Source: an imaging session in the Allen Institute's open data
# At the top of layer 2, running quiets the background and amplifies small things

Just beneath the almost cell-free surface of the visual cortex lies the first tier of excitatory neurons. While this mouse sat still, a high-contrast grating filling the whole screen left that tier about as active as a blank screen did. A small patch of the same grating doubled its activity. When the mouse ran, activity during the patch tripled again, activity during the full screen rose by a third, and activity on the blank screen almost vanished.

Running therefore made both gratings stand out from the background, and the patch gained by far the most. The eye helped, turning during runs to carry the cells' receptive fields onto the patch. The tripling holds at similar eye positions, although part of it goes with the arousal that accompanies running. Size alone did not hold these cells down, since full-screen photographs drove them as strongly as the patch did at rest.

## The cells and the experiment

Excitatory neurons in layer 2 of primary visual cortex receive visual drive from the layers below, and feedback from other areas through dendrites in layer 1. Each has a receptive field, the small region of the scene that excites it. Pattern outside that region usually inhibits it, an effect called surround suppression.

The recording comes from the Allen Institute's V1 Deep Dive project. An adult male mouse, head-fixed but free to run, watched a screen for about an hour with no task. Its excitatory cells carried the calcium indicator GCaMP6s and were imaged six times a second in six planes, 50 to 130 µm deep. The volume straddles the border of layers 1 and 2: the top plane contributed 2 cells and the bottom one 224. Counting each cell once, even if it appeared in several planes, leaves 623.

The mouse saw drifting gratings lasting two seconds, either full-screen or in a 30° patch, with the two sizes in separate blocks. It also saw small bright and dark spots, photographs at about three per second, a 30-second film repeated 30 times, and five minutes of plain grey. It ran about a fifth of the time.

"Activity" below means calcium events that stand clearly above the glow of the surrounding axons and dendrites, a strict standard that misses weak firing and enlarges ratios. It is scaled so that the population average on the grey screen equals 1. By that standard, 19% of cells were tuned to full-screen gratings and 20% to patches, 15% had a receptive field that spots could map, a quarter to a third distinguished photographs and about 40% followed the film. In all, 77% did at least one of these.

## At rest, a large grating changes which cells fire, but hardly how much

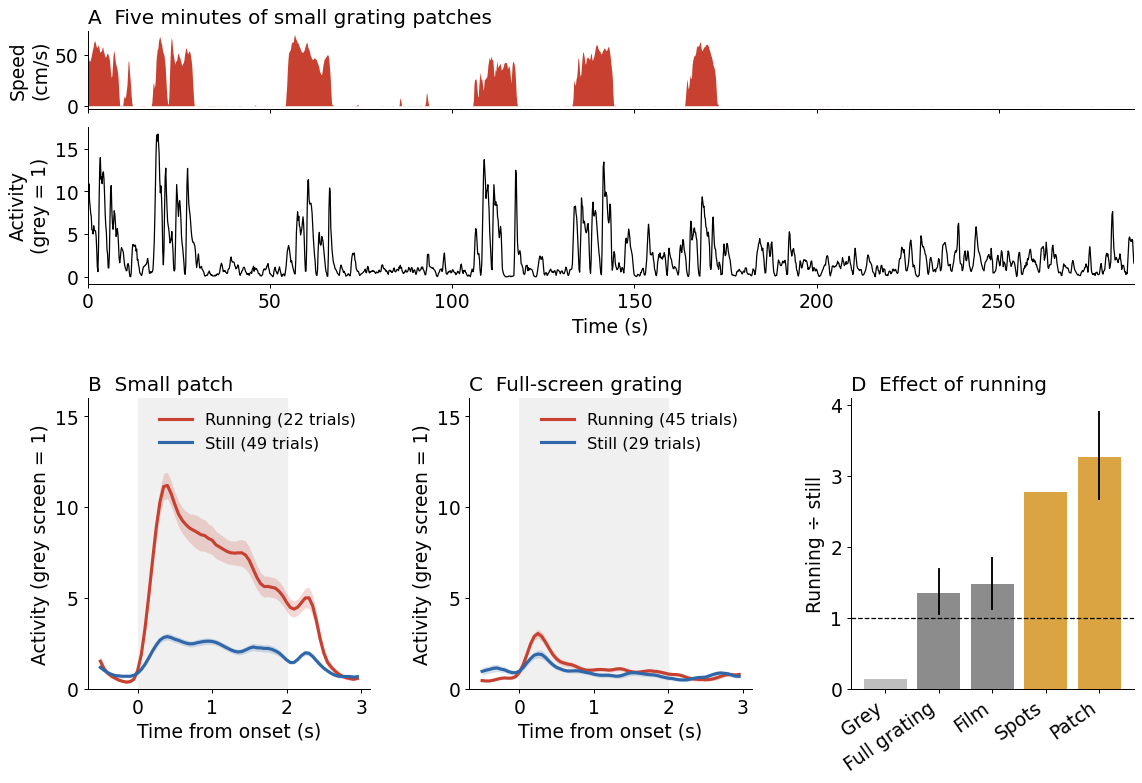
Panels B and C show the population's response to the two sizes of grating. In the still mouse, a full-screen grating produced a brief rise to 1.9, peaking a quarter of a second after onset. During its second half, activity was 0.8, slightly below the grey-screen level. About 3% of cells fired on a given trial, much as in any two seconds of grey. The patch, when it lay over most of the receptive fields, held activity at 2.3 and kept it raised throughout.

The few cells that did answer the large grating were very precise. Turning it 30° from a typical cell's best direction cut the response to 8%, compared with about 40% for the patch. Only 34 cells were tuned to both sizes, not far above the 25 expected by chance. Those cells preferred nearly the same orientation in both, with a median difference of 7°.

The probable mechanism is inhibition that grows with the size of the grating. Somatostatin interneurons are known to respond well to large patterns and to inhibit excitatory cells. Inhibition arriving slightly after excitation would explain the brief onset response, and would let only the best-matched cells keep firing. Some of the difference may be physical, since a patch containing only one or two stripes defines an orientation less exactly, and its edge crossed many of the receptive fields.

## Running lowers the background and adds most to the patch

Each bout of running during the patches brought a surge of activity (panel A). With the eye in a similar position, running raised activity during the patch from 2.3 to 7.6, a factor of 3.3 (95% interval 2.7 to 3.9). It raised activity during the full screen by a factor of only 1.35 (1.1 to 1.7). It multiplied activity by 2.8 during small spots, in just 21 seconds of running, and by 1.5 during the film (panel D).

Running brought in extra cells. The share firing on a patch trial doubled from 8% to 16%, and the responses of those that fired grew by about half. For the full screen, the share stayed at 3%. Among the 34 cells tuned to both sizes, the running factors were closer, at 2.0 and 1.6. Much of the contrast thus comes from cells that respond weakly until a small stimulus and running coincide.

On the grey screen, running nearly silenced the population, cutting activity to a seventh. That figure rests on 13 seconds, but another 17 seconds of running in pauses and blank trials gave a similar fall. Running also halved activity in the grey gaps between full-screen gratings, though it did not detectably lower it between patches. The small rise for the full screen therefore hides a real change. Measured from the preceding gap, its response grew from nothing at rest to 0.85 during running, while the patch response grew from 1.4 to 6.7.

Movement of the brain is an unlikely explanation, because the surges were locked to the stimulus and vanished on the two blank trials during those runs. Arousal is harder to set aside. The patch comparison rests on 22 running trials in seven bouts, set against a few long still spells in which the pupil was a third narrower. Even in the still mouse, at a given eye position, that difference in pupil width corresponded to about 1.5 times the activity. Allowing together for eye position, pupil size and time within the block narrows the running factors to about 2 for the patch and 1.5 for the full screen, a gap that could be chance.

Ayaz and colleagues (2013, Current Biology), recording deeper in the cortex, found that running raises spontaneous firing and adds most to the responses to large stimuli, weakening surround suppression. Here spontaneous activity fell and the small stimulus gained most. Whether suppression itself grew is unresolved. In total activity, the patch's lead over the full screen widened from 2.3-fold at rest to 5.5-fold during running. Above the background, however, the full screen went from none of the patch's response to an eighth of it.

A possible explanation for the patch's large gain comes from Dipoppa and colleagues (2018, Neuron). They found that running boosts the responses of somatostatin cells to large stimuli, and those of VIP interneurons, which inhibit somatostatin cells, to small stimuli. A small stimulus during running would then release excitatory cells from inhibition, while a large one would recruit more of it. No interneurons were recorded here, so this remains a hypothesis.

## The eye decides whether these cells see the patch

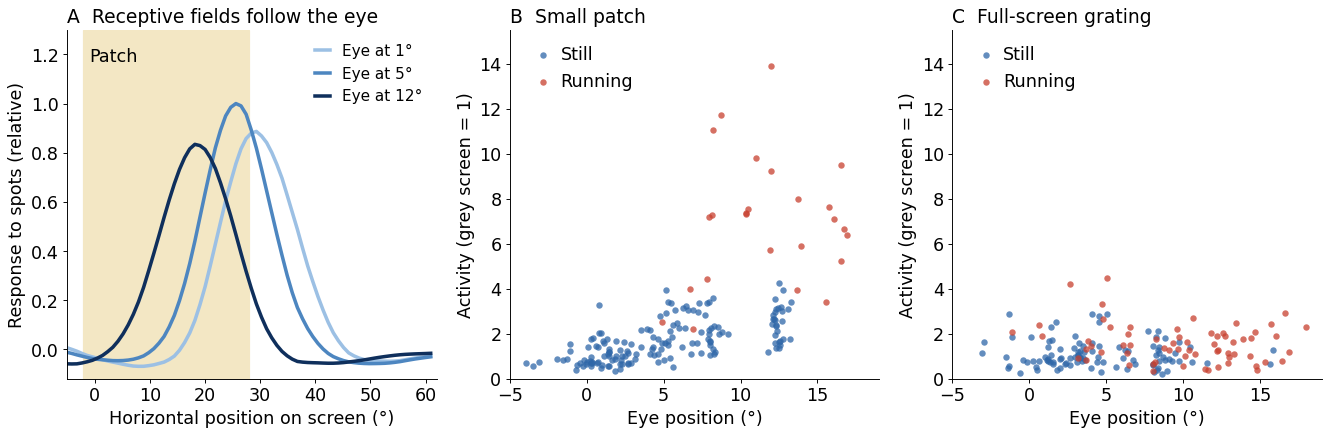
A head-fixed mouse does not hold its gaze. This one made about 350 quick horizontal eye movements, typically of 8°, and its eye ranged over about 15°. That is as wide as the cells' average receptive field. The fields moved with the eye, from 30° off the screen's centre at one end of the range to 19° at the other (panel A; this shift also supplies the scale of degrees for eye position). Knowing where the eye pointed improved the prediction of responses to new spots in 95% of 86 well-mapped cells.

The patch ended at about 28°, so the eye carried the receptive fields on and off it. About a third of their centres lay inside it at one end of the range, and two thirds at the other. In the still mouse, the patch response rose from 1.0 to 2.3 across the range of eye positions. The trial-by-trial correlation was 0.65, and it appeared in both patch blocks, half an hour apart. The full-screen response, which should not depend on where the eye points, had a correlation of −0.01 (panels B and C).

During running the eye sat about 5.5° further in the favourable direction. Ignoring this would inflate the effect of running on the patch response from 3.3 to 4.1. Yet running trials stand well above still trials at the same eye position. Behaviour reaches these cells by two routes: it moves the image on the retina, and it changes how strongly the circuit responds to that image.

## Each kind of stimulus has its own leading cells

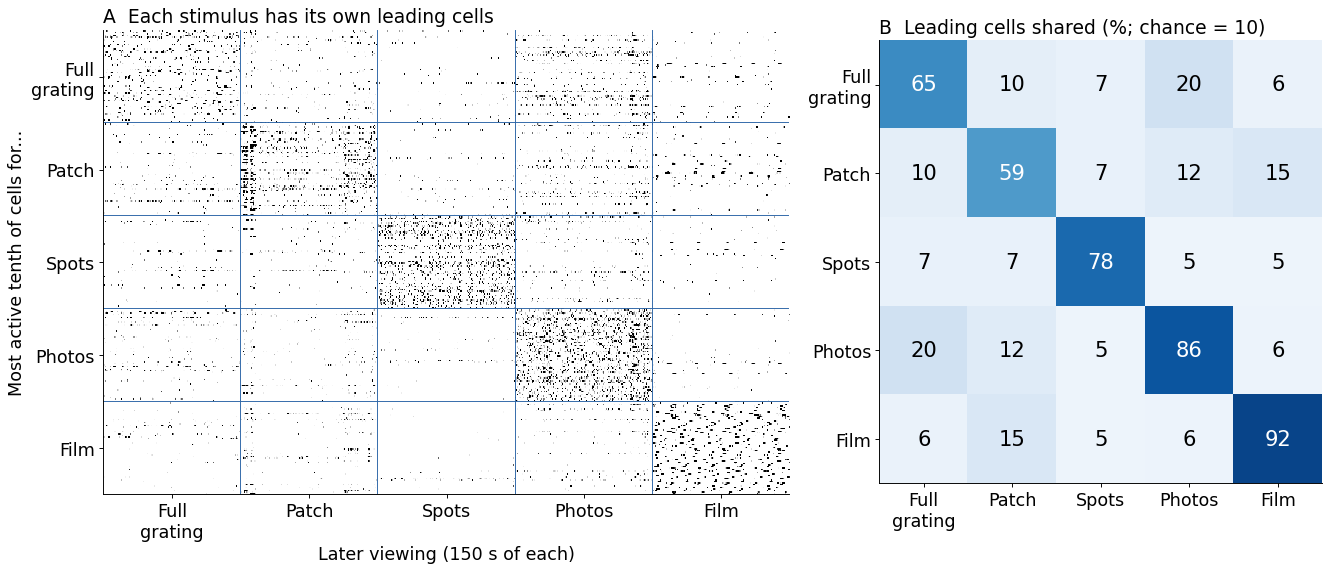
For any one kind of stimulus, a tenth of the cells did most of the work. The 63 cells most active during the first half of its presentation supplied 52% to 79% of all activity in the second half (35% to 49% if faint, noisy events are counted too). On average 76% of them were still in the top tenth.

Only 9% of them were in the top tenth for a different kind of stimulus, where chance is 10%. Photographs and the film shared just 6%. The largest overlap, 20%, joined photographs and full-screen gratings. Slow drift cannot explain the turnover, because 92% of the film's leaders returned when it was shown again nearly half an hour later. Nor can running, since the pattern was the same in still periods alone.

This need not mean that there are "film cells" and "photograph cells". The first and last 15 seconds of the film shared only 16% of their leaders. A typical film-driven cell exceeded half its peak response for just 0.7 seconds of the 30, and a typical photograph-driven cell did so for 2 of 118 pictures. These narrow preferences were dependable: a film cell's response profile correlated at a median of 0.88 between the two viewings.

The likely cause is a high threshold for firing, which only a close match between stimulus and inputs can cross. The first and last 59 photographs of a sequence shared more of their leaders, 54%. They may simply hold more varied scenes than 15 seconds of film, or some cells may favour abrupt changes of the whole scene.

## The recent past matters for about a second

The first photograph after a grey screen evoked about five times the activity that the same picture evoked later (5.6 and 4.7 times, on the two occasions). It drove 7% of cells, against the usual 1% to 2%. The excess was gone by the fourth or fifth picture, a little over a second later, although those pictures were also appearing for the first time in the block. The burst therefore seems to mark the change from blank to pattern more than the novelty of a picture.

Within the stream, the preceding picture left a smaller trace. The 118 photographs were shown in two fixed orders. Population responses correlated at 0.49 between repeats in the same order, and at 0.37 across orders. About half of that gap was earlier firing spilling into the next picture. Among cells that had been silent just beforehand, the values were 0.41 and 0.35.

Longer intervals left little that was specific to the stimulus. A grating that followed one of the same orientation, after a second of grey, evoked 97% of the response that followed a very different one. Patches showed no reliable change either. Twelve photographs looping every 3.8 seconds settled at the same activity, 2.4, as they evoked when they recurred about every 37 seconds.

There was also a slower, general decline at the start of some blocks. The film's first showing evoked 3.1 and later ones about 1.5, though arousal may have contributed. Synaptic depression and quickly recruited inhibition could both produce the fast effects, and this recording cannot separate them.

## Neighbours share a place in the scene and little else

Receptive fields moved across the screen in an orderly way, by about 7.5° horizontally per 100 µm of cortex. Cells 25 to 100 µm apart accordingly had more similar spot maps than cells over 200 µm apart, with correlations of 0.09 and 0.03.

Other properties barely followed distance. Similarity of tuning to full-screen gratings was 0.016 for near pairs and 0.014 for far pairs. For the film it was 0.007 and 0.009, and for spontaneous activity 0.012 and 0.011. The leading cells for different stimuli were intermingled. This fits the known arrangement in mice, where incoming axons preserve a map of space while cells with different feature preferences lie side by side.

The shallowest cells were harder to drive. Of the 71 at 50 to 82 µm, a tenth or fewer were tuned to full-screen gratings, against 21% of deeper cells, and their activity during those gratings was a quarter as high. They were also about half as often tuned to patches, and a third as active during spots. The film was the exception: about 40% of both groups followed it, so poor signal is unlikely to be the main cause. The shallow cells lay mostly near the edges of the imaged area, but deeper cells at the same locations were tuned to full-screen gratings at the normal rate, 20%.

O'Herron and colleagues (2020, eNeuro) found that responsiveness to full-screen gratings nearly doubles between 150 and 350 µm, and raised surround suppression as one possible reason. This session suggests that the trend continues to the very top of layer 2. Small stimuli were affected too, so surround suppression is unlikely to be the whole reason. With so few shallow cells, this needs repeating.

## A few cells prefer an empty screen

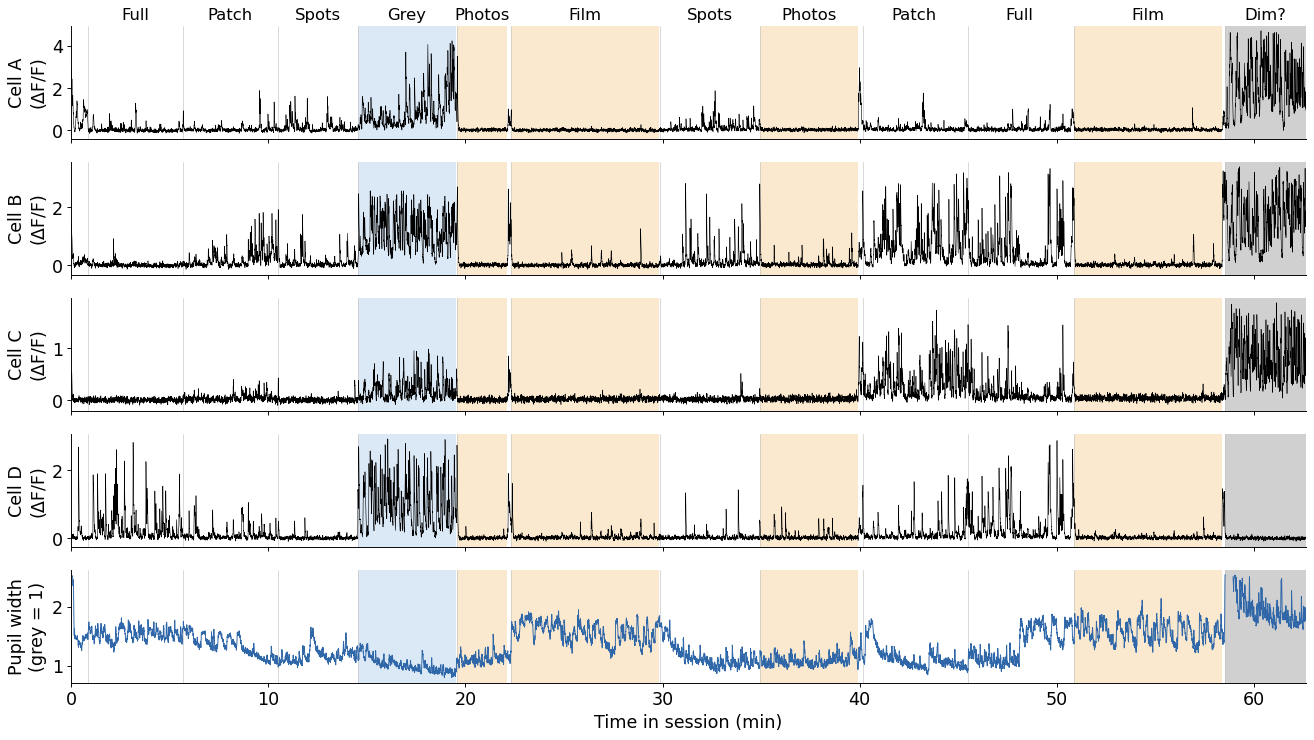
About 25 cells, 4% of the population, were at least ten times more active on grey than during natural scenes, and supplied nearly half of all activity on grey. The figure shows four extreme examples, roughly 100 to 420 µm apart and each at least 35 times more active on grey. Together these four produced a quarter of the activity on grey and only 0.2% of it during the film. They came back on in the brief grey pauses between stimulus blocks, where their calcium was raised most of the time. They also fired during the grating blocks, which contained much grey, and cell C was about as active in the patch blocks as on the empty screen.

Running quieted these cells even on grey, but arousal alone does not explain them. They were suppressed during the photographs, when the mouse was still and its pupil small, and during the film, when it often ran and its pupil was wide. They resemble the suppressed-by-contrast cells known from the retina and thalamus. They may inherit that signal, or they may be unusually excitable cells that fire whenever visually driven inhibition lifts.

The end of the session split the four. About eight seconds after the last film, the pupil abruptly widened by three quarters, and it only partly recovered over the remaining four minutes. The screen probably dimmed, although nothing was logged. Cells A, B and C reached their highest activity of the session, while cell D fell completely silent. Brightness may be what separates them.

Altogether 30 to 40 cells were more than twice as active throughout this final period as under any of the main stimuli. They supplied 62% of its activity, against about 1% during the film. Some followed eye position, so the screen may not have been featureless.

## What this suggests

In this one mouse, the top of layer 2 kept its total activity within a narrow range, about 1 to 2.5 on average for every kind of stimulus, while the identity of the most active cells changed almost completely. Even the blank screen had its own cells. The population rose above that range mainly when a scene appeared abruptly, or when something small fell on its receptive fields while the animal ran. It fell far below it when the animal ran with nothing to see.

One guess is that this tier tells other areas about local objects and sudden changes, and that running, or the arousal that comes with it, makes that message stand out. A test would need patches of several sizes, interleaved and kept centred on the moving receptive fields, with interneurons and deeper layers recorded in the same animal.

